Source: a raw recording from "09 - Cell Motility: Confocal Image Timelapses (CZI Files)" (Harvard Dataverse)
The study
Live cells with a constitutive red reporter were imaged hourly in hydrogels (3D culture inferred) by confocal z-stack. Species, cell type and gel composition are not stated. Conditions are Control, Stiff and CondMed (inferred: untreated, stiffened gel, conditioned medium), each with three gels and three fields per gel, in four sessions.

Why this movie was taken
It is one field of that motility collection: Stiff, gel 2, field 2, last session. Left, grey: red reporter used for cell tracking, maximum projection of 27 planes (nominal step 5.67 µm), so depth is lost. Right: the same signal in red over brightfield (middle plane only), used by the authors to track gel drift. 10x/0.30 objective; each panel is the same 639 µm field, 1.07 µm/pixel. Ten frames, 1 h apart, labelled 65-74 h (file clocks suggest up to 1 h earlier); hour 0 and the timing of any stiffening are unknown. Contrast is fixed within the movie; the brightest parts saturate. Drift in xy and focus is uncorrected: motion shared by the whole field is gel or stage drift, and cells may brighten or fade by entering or leaving the imaged depth. Lack of red does not mean lack of reporter. Large round brightfield outlines are unidentified.

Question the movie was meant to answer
Do cells in this gel move or change shape over these hours, apart from motion shared by the whole field, and how?

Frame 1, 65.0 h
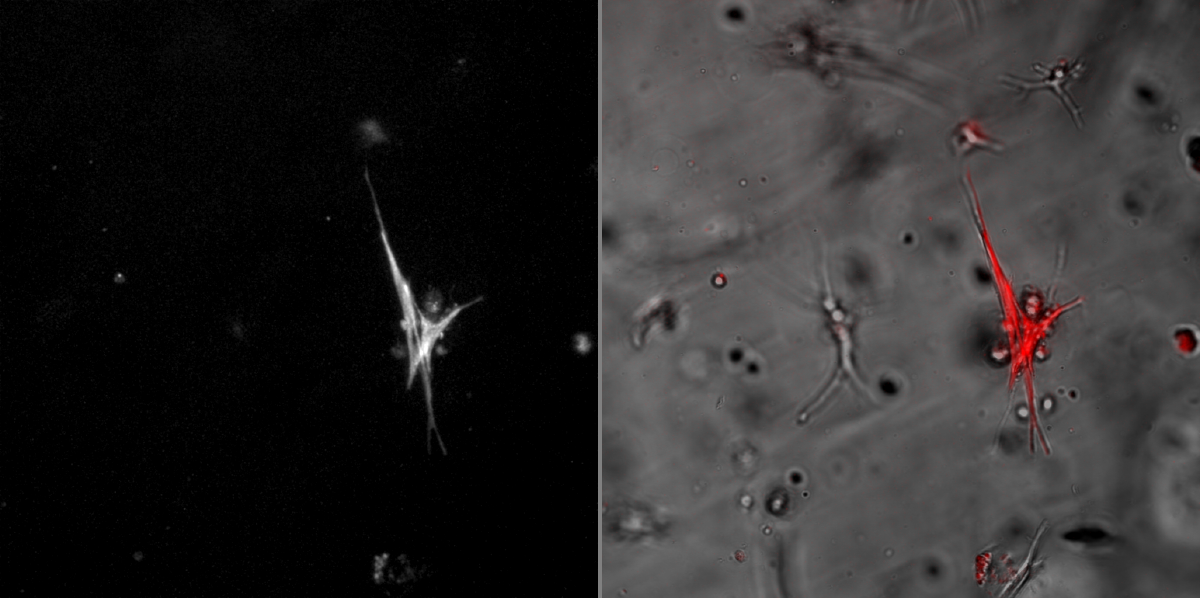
This system is a sparse population of living cells, probably embedded in a stiffened hydrogel, where each cell must make its own room to spread. In other 3D gels, mesenchymal cells extend actin- and microtubule-supported processes, grip the matrix through integrins, pull with actomyosin, and open paths by cleaving or deforming the network. The cell body advances only if the front holds while the rear lets go; a stiffer or denser network can anchor protrusions yet block the body. The movie tests which of these happens over nine hours.

By 65 h some cells have already spread extensively. The brightest reporter-positive structure spans about 300 µm, with a long tapering process, a shorter side arm and an opposite process that forks near its tip. Its several parallel strands suggest either one highly branched cell or two or more cells overlapping in the projection. Small rounded bodies with weaker reporter cluster around its centre; they could be rounded cells, blebs or debris. Brightfield shows other branched cells with little visible reporter, so spreading is not confined to the bright one. A compact reporter-positive cell lies just beyond the long process's tip, but contact cannot be judged. Motility cannot yet be read from one frame.

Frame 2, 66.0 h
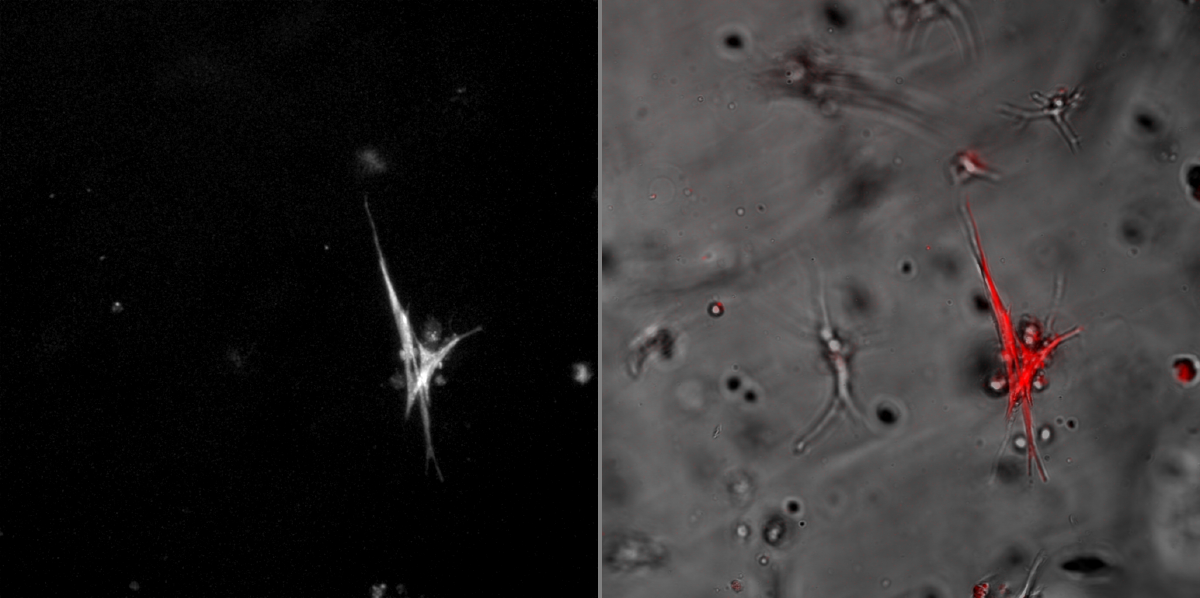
The spread cells hold their places in the gel this hour, but one of their attachments is beginning to give way. The whole field shifts together by about 30 µm, cells, rounded bodies and debris alike, so this is gel or stage drift. Once it is discounted, the brightest structure keeps its core, long process and side arm, the compact cell beyond the long tip keeps its distance to within a few micrometres, and the branched cells in brightfield keep their arms.

The exception is the fork on the opposite process. Its inner prong, about as long as its partner at 65 h, shortens from roughly 27 to 18 µm and thins, while the outer prong changes little. Brightfield shows the same shortening, so this is not merely fading reporter; a small bead is left where the tip had been. The prong has probably lost its hold at the tip and is being drawn in, while the other anchors keep the body still. The small rounded bodies stay around the structure, so they are probably attached to it or trapped beside it.

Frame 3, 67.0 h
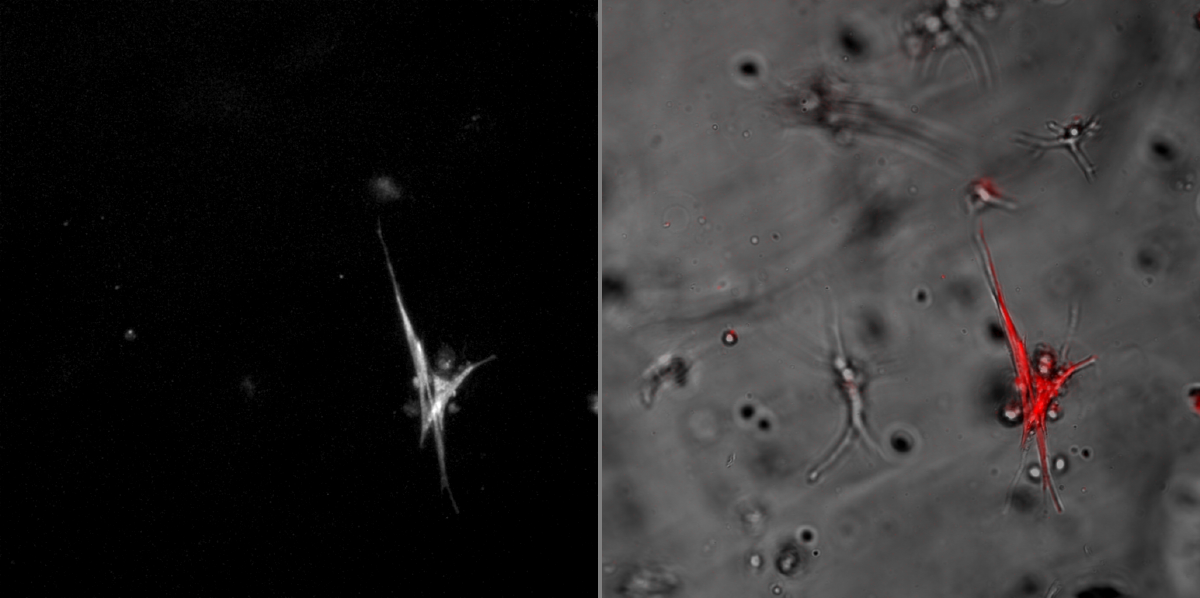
One slender prong of the brightest structure is withdrawing while the rest of the cell stays put. The inner prong of the fork falls from roughly 18 µm to a stub of 7–8 µm, losing about 10 µm in an hour, in both reporter and brightfield. The reporter dims modestly along the whole structure, but the outer prong keeps its length, so the shortening is local. In models of 3D migration, a protrusion retracts once its adhesion disassembles, and competing protrusions decide whether the body moves (PMC6980736). Here the loss of one thin arm does not shift the body, so the remaining arms probably carry the load, or the network confines it. The bead near the old tip stays in place, perhaps a membrane remnant, perhaps just a particle.

The field drifts by about 35 µm in much the same direction; with that removed, the long process, side arm, compact cell and branched brightfield cells keep their places to within a few micrometres. The bright rounded body at the field's edge is being carried out of view, not migrating away. The small rounded bodies keep their places.

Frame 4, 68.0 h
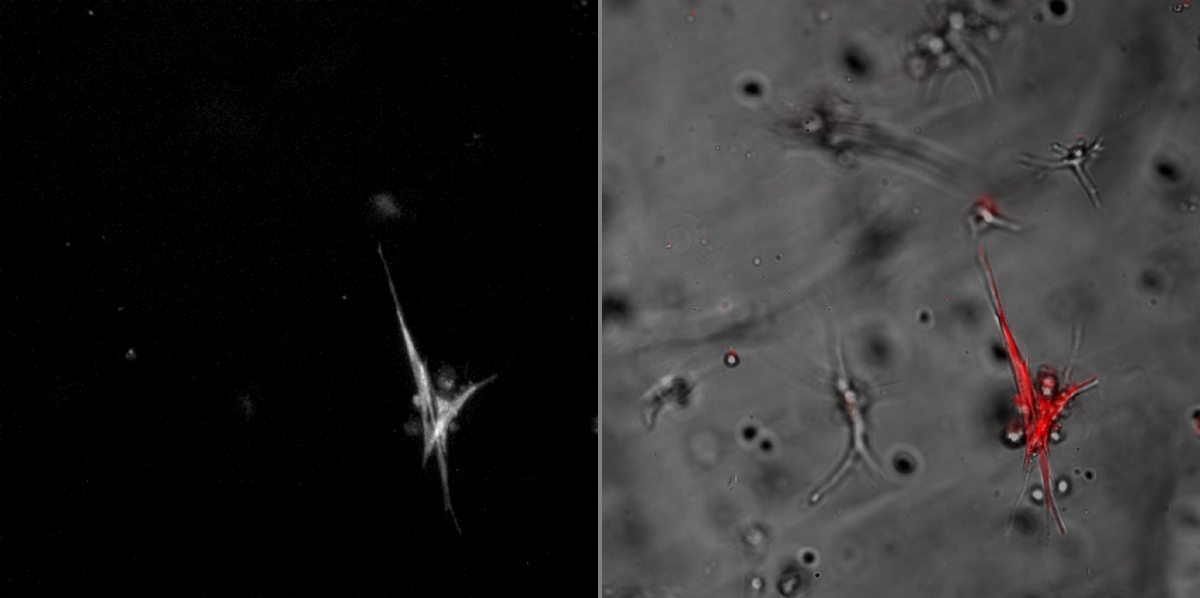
The spread cells stay anchored this hour, and the retraction at the fork has stopped: the inner prong remains a stub of 7–8 µm, fainter in brightfield, while the outer prong still reaches about 30 µm. The field drifts by about 23 µm, less than before; relative to nearby gel particles, the centre of the brightest structure moves by no more than a couple of micrometres, and the branched cells in brightfield keep their arms. Losing one thin arm has therefore not been followed by travel, as expected if the other attachments or the surrounding network hold the body.

The long process's visible tip ends several micrometres farther from the compact cell, and the side arm's end looks dimmer. The core, arms and compact cell all lose reporter brightness together, however, so thin ends are simply harder to detect, and part of the wider gap is a small shift of the compact cell in the projection. Brightfield shows the side arm reaching as far as before. Neither arm is shown to retract. The small rounded bodies travel with the structure, still unidentified.

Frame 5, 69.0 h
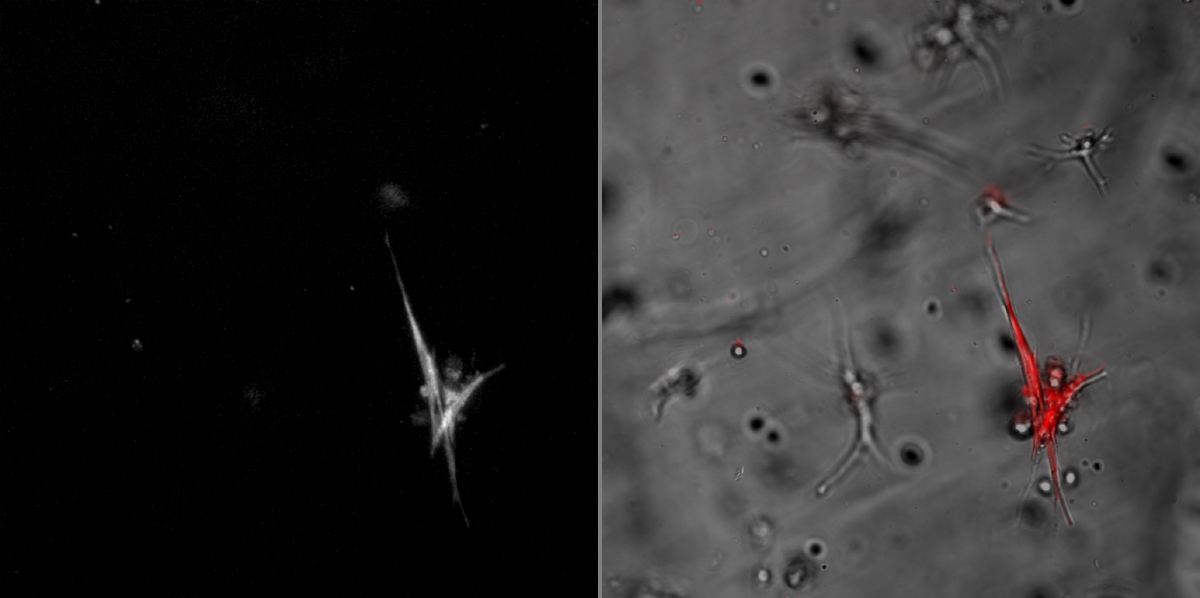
The spread cells keep their anchorage this hour with no clear net migration, even though the gel's drift changes direction. The field now moves about 12 µm, partly back along the path it had been following, and every cell is carried with it. Against nearby gel particles, the core and arm bases of the brightest structure stay within about 2 µm, and the small rounded bodies travel with it. The branched cells in brightfield keep their layout; their small differences could be focus.

The long process has not measurably shortened further. Its visible tip keeps its gap to the compact cell to within a micrometre or two, although the thin stretch just behind it is now so faint that it nearly drops out. The inner prong of the fork remains a stub of 8–9 µm beside the full-length outer prong, and the side arm still reaches as far. A stable stub means the earlier withdrawal neither spread to the other arms nor reversed. Persisting attachment elsewhere, or confinement by the network, would explain a body that stays where it is; these images cannot tell which.

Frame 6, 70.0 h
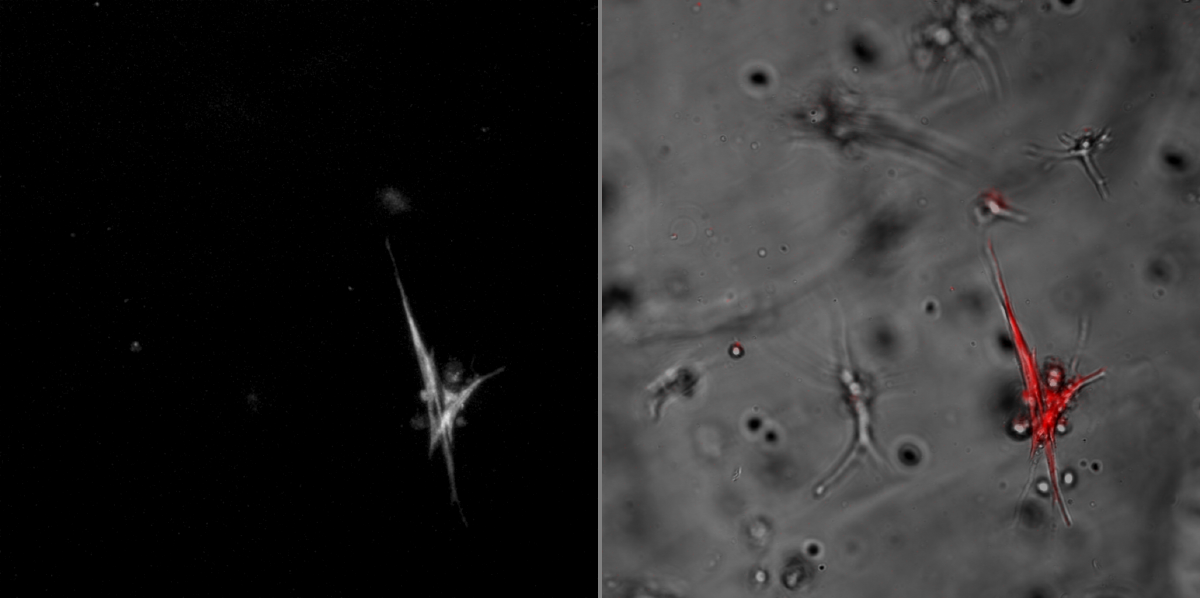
The spread cells remain anchored, and this interval is the easiest to read because field drift has nearly stopped, at about 2 µm. The core of the brightest structure and the outer prong of the fork stay in place to within about that distance, and the branched cells in brightfield keep their arms. With so little drift, the lack of body travel is unlikely to be an artefact of drift correction.

The visible tip of the long process stays within about 2 µm of its earlier gap to the compact cell, and the side arm reaches almost as far. The reporter is fainter again throughout the structure, so the thin ends look ragged without having moved. The inner prong of the fork is still only a short stub, beside an outer prong that holds its length in brightfield. Adhesion turnover and traction may continue underneath, but neither is visible here, and nothing in this interval shows a further attachment giving way to let the body advance.

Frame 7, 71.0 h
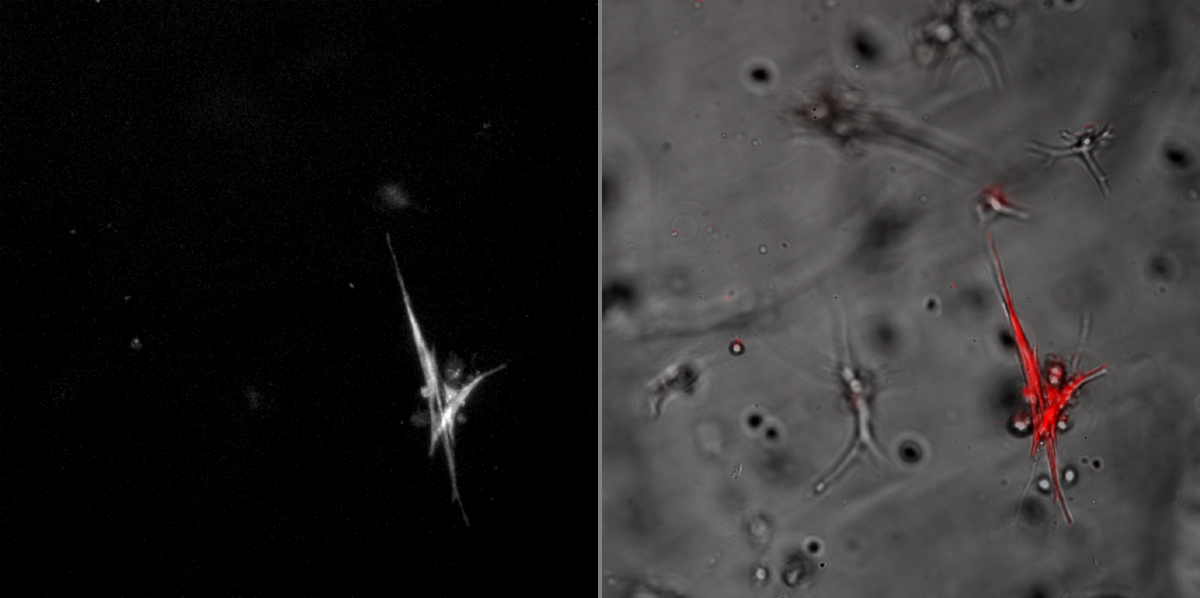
The spread cells stay anchored, and no body advances. Drift is only about 3 µm. The brightest structure's core and the outer prong of its fork hold their places to within about 2 µm, the small rounded bodies stay beside it, and the branched cells in brightfield keep their arms.

The long process's visible tip reaches perhaps 2–3 µm farther toward the compact cell, and the side arm's outer end is easier to see. The reporter is brighter along the whole structure, and the background speckle has risen too, so this is more likely better detection than new expression or growth. The fork offers a useful contrast: its inner prong is still a stub of 8–9 µm although overall brightness is back to about what it was at 65 h, when the prong reached 27 µm. That shortening was therefore a real retraction, whereas the long tip's small shifts can be explained by detection. Whether attachment of the remaining arms or network confinement keeps the body in place remains open.

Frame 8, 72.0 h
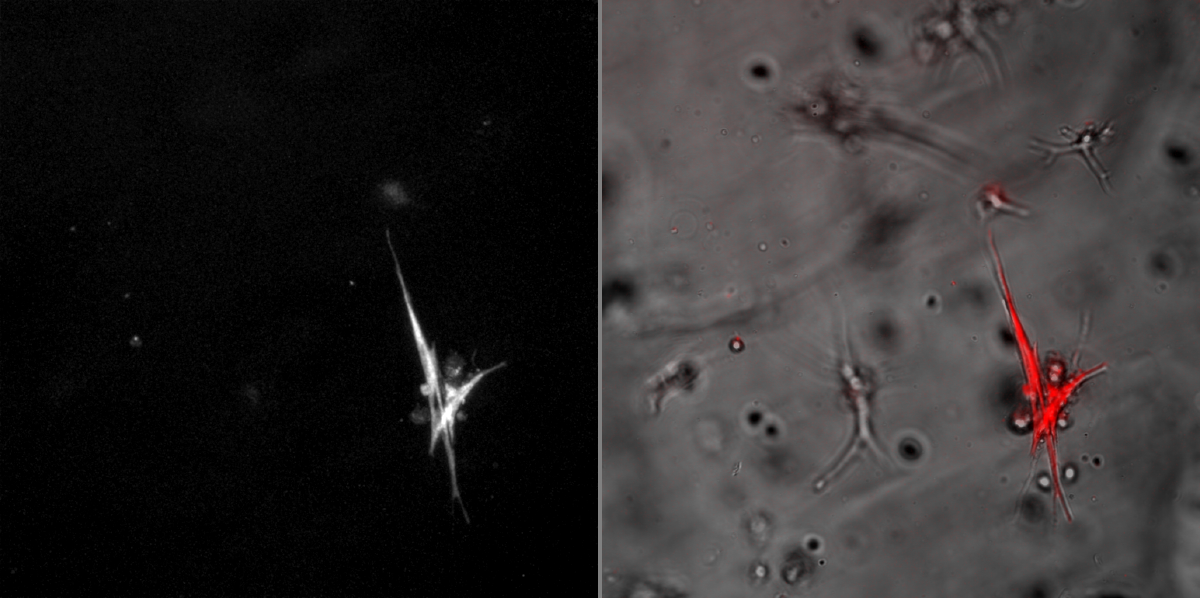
The spread cells remain anchored with no body advancing, while the arm that had retracted shows signs of extending again. The field drifts by about 3 µm, and the brightest structure's core, side-arm tip and attendant rounded bodies move with it; the branched cells in brightfield keep their arms. The fork's inner prong, a stub of 8–9 µm an hour ago, now continues as a faint thread to about 20 µm along its former path. A matching dark line lengthens in brightfield, and the outer prong hardly brightens, so better reporter detection alone does not explain it. The cell is probably re-extending a thin process or refilling a tether left by the retraction; in other cells, retraction fibres can be tens of micrometres long but only about 100 nm thick (PMC7617726). A small focus change remains possible.

Elsewhere, the reporter and its background rise together. That explains why the faint curved strand beside the upper rounded body is easier to see, and probably why the long process's tip seems to reach 2–5 µm closer to the compact cell. Neither is shown to be growth.

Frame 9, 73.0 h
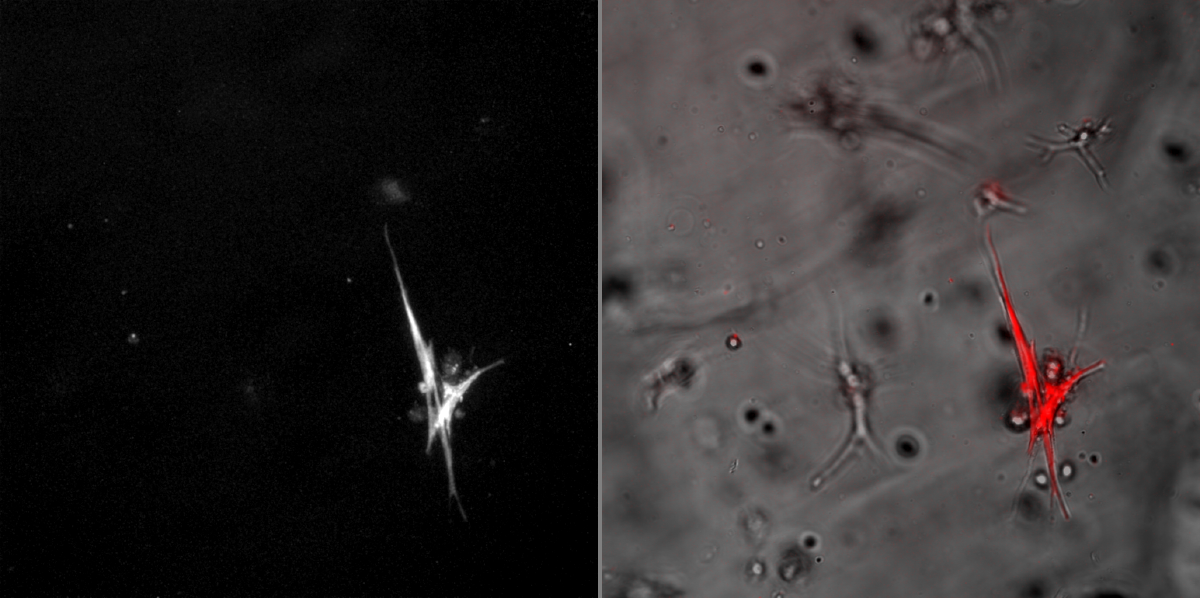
The spread cells remain anchored, with no body advancing and no arm letting go this hour. The field drifts by about 4 µm; once that is removed, the brightest structure's core, side-arm tip and the outer prong of its fork hold their places to within about 2 µm, and the branched cells in brightfield keep their arms. The inner prong keeps its thin thread, visible to about 15 µm in reporter and still present in brightfield, so its partial re-extension has lasted beyond a single frame but has not regained its former thickness.

The long process's visible tip ends perhaps 1–3 µm closer to the compact cell, too little to count as outgrowth. The faint curved strand is slightly dimmer, as expected of an existing thin extension near the detection limit. The upper rounded body keeps its few bright reporter spots, in the same place as at 65 h. They could be clustered reporter, perhaps in vesicles of a stressed or dying cell or in ingested debris, but nothing here marks which. The structure can evidently rework one slender arm without measurable creep of its body.

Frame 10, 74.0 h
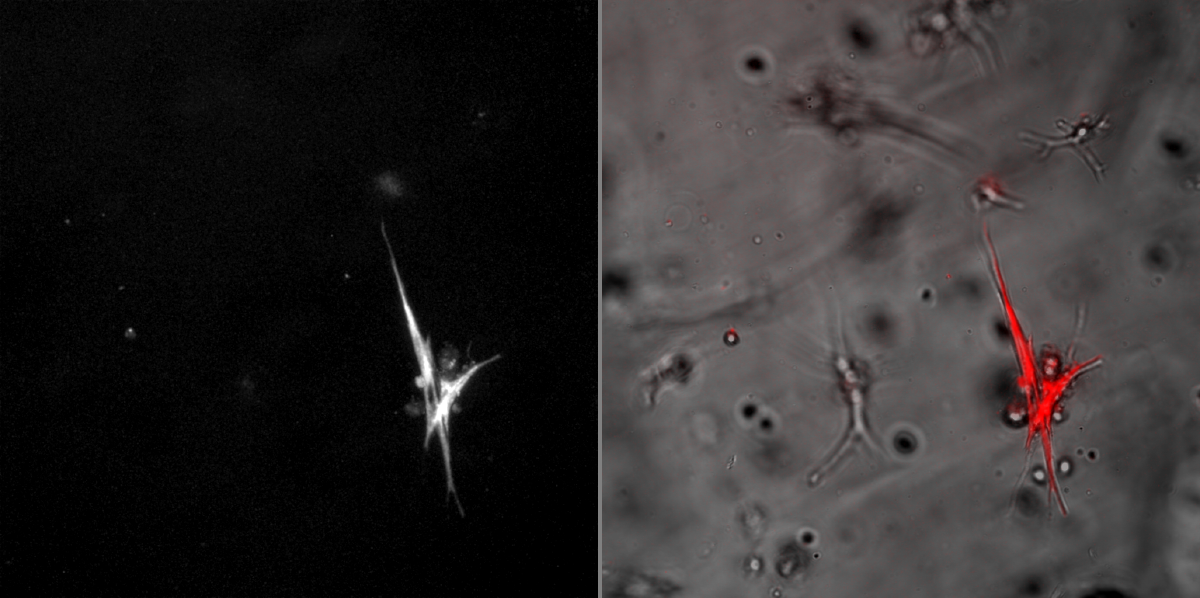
The spread cells finish the movie anchored and with no clear net migration, though one slender arm has been remodelled. The field drifts by about 5 µm over this hour; once that is discounted, the brightest structure's core, side-arm tip and outer fork prong stay within about 2 µm of their places, and the branched cells in brightfield keep their arms. The inner prong still carries its thin thread, to about 16–20 µm, shorter and fainter than the prong seen at 65 h. The long process's visible tip may end 1–4 µm farther from the compact cell, within its usual fluctuation.

The bright spots in the upper rounded body keep their place, as they have since 65 h, which makes random noise unlikely, but neither their identity nor the body's viability is shown. The faint curved strand also persists.

Over these nine hours, the bodies stay put while a thin process withdraws and partly returns. Steady anchorage, confinement by the network or low contractile activity could each explain that. It cannot be attributed to stiffening: most reporter-positive cells in two control fields from the same session also stay roughly in place.

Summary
The cells, probably embedded in a hydrogel, were already spread at 65 h and stayed in place to 74 h without travelling. In other 3D gels, such cells hold the matrix through integrins, pull with actomyosin, and advance only when the front holds, the rear releases and the network lets the body through. None of these steps is labelled here.

The field moved about 64 µm by 67 h and 87 µm by 68 h, then partly reversed from 69 h. Against nearby particles, the brightest structure kept its core, side arm and long process. The clear shape change is at its fork: the inner prong shortened from about 27 µm at 65 h to 18 µm at 66 h and a 7–8 µm stub at 67 h, in both reporter and brightfield, then partly returned as a thin thread by 72 h. The long process's visible tip varied by several micrometres, largely as reporter brightness fell to 70 h and rose afterwards. That brightness change also occurs in control fields from the same session, so it is probably an imaging effect. Steady anchorage, confinement or low contractility could each explain the still bodies.

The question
Yes for shape, no for travel. No cell that can be followed clearly migrates apart from the field: from 65 to 74 h, the brightest structure, the compact cell and the branched brightfield cells keep their layout apart from a slight spreading of the whole field. The nearly drift-free interval ending at 70 h is the cleanest evidence. One thin prong does change: it retracts at about 10 µm/h between 65 and 67 h and partly re-extends between 71 and 72 h, without moving the body. Compare 65 with 71 h, when overall brightness matches. The re-extension is less certain than the retraction, because focus could contribute. Residual movement of a few micrometres, motion in depth and protrusions lasting minutes would be missed. Most reporter-positive cells in two control fields also stay roughly in place, so the movie gives no reason to credit stiffening for the stillness.

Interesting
1. Branched cells sharp in the middle plane show little reporter beside one very bright structure. Because that plane should lie within the projected stack, depth alone is an unlikely cause; expression probably varies, or silencing or poor health lowers it. I am fairly sure of the difference, not its cause. Reporter immunostaining with nuclear and viability dyes would test it.

2. Rounded bodies stay around the bright structure for nine hours, and the upper one carries bright spots in the same place throughout. They could be attached cells, long-lived blebs, or remnants being engulfed. Their association is clear, but their identity is not. Membrane, nuclear and caspase labels at higher magnification could decide.

3. Gel features spread apart by roughly 2% along one axis and 1% along the other between 65 and 74 h. A second stiff field expands by about 2.5%, while two control fields change by less than 1%, so the stiffened gels may be swelling and passively stretching the cells they hold. My confidence is moderate for the spreading and low for its cause, with so few fields. Tracking embedded beads in 3D, with and without cells, would test it.

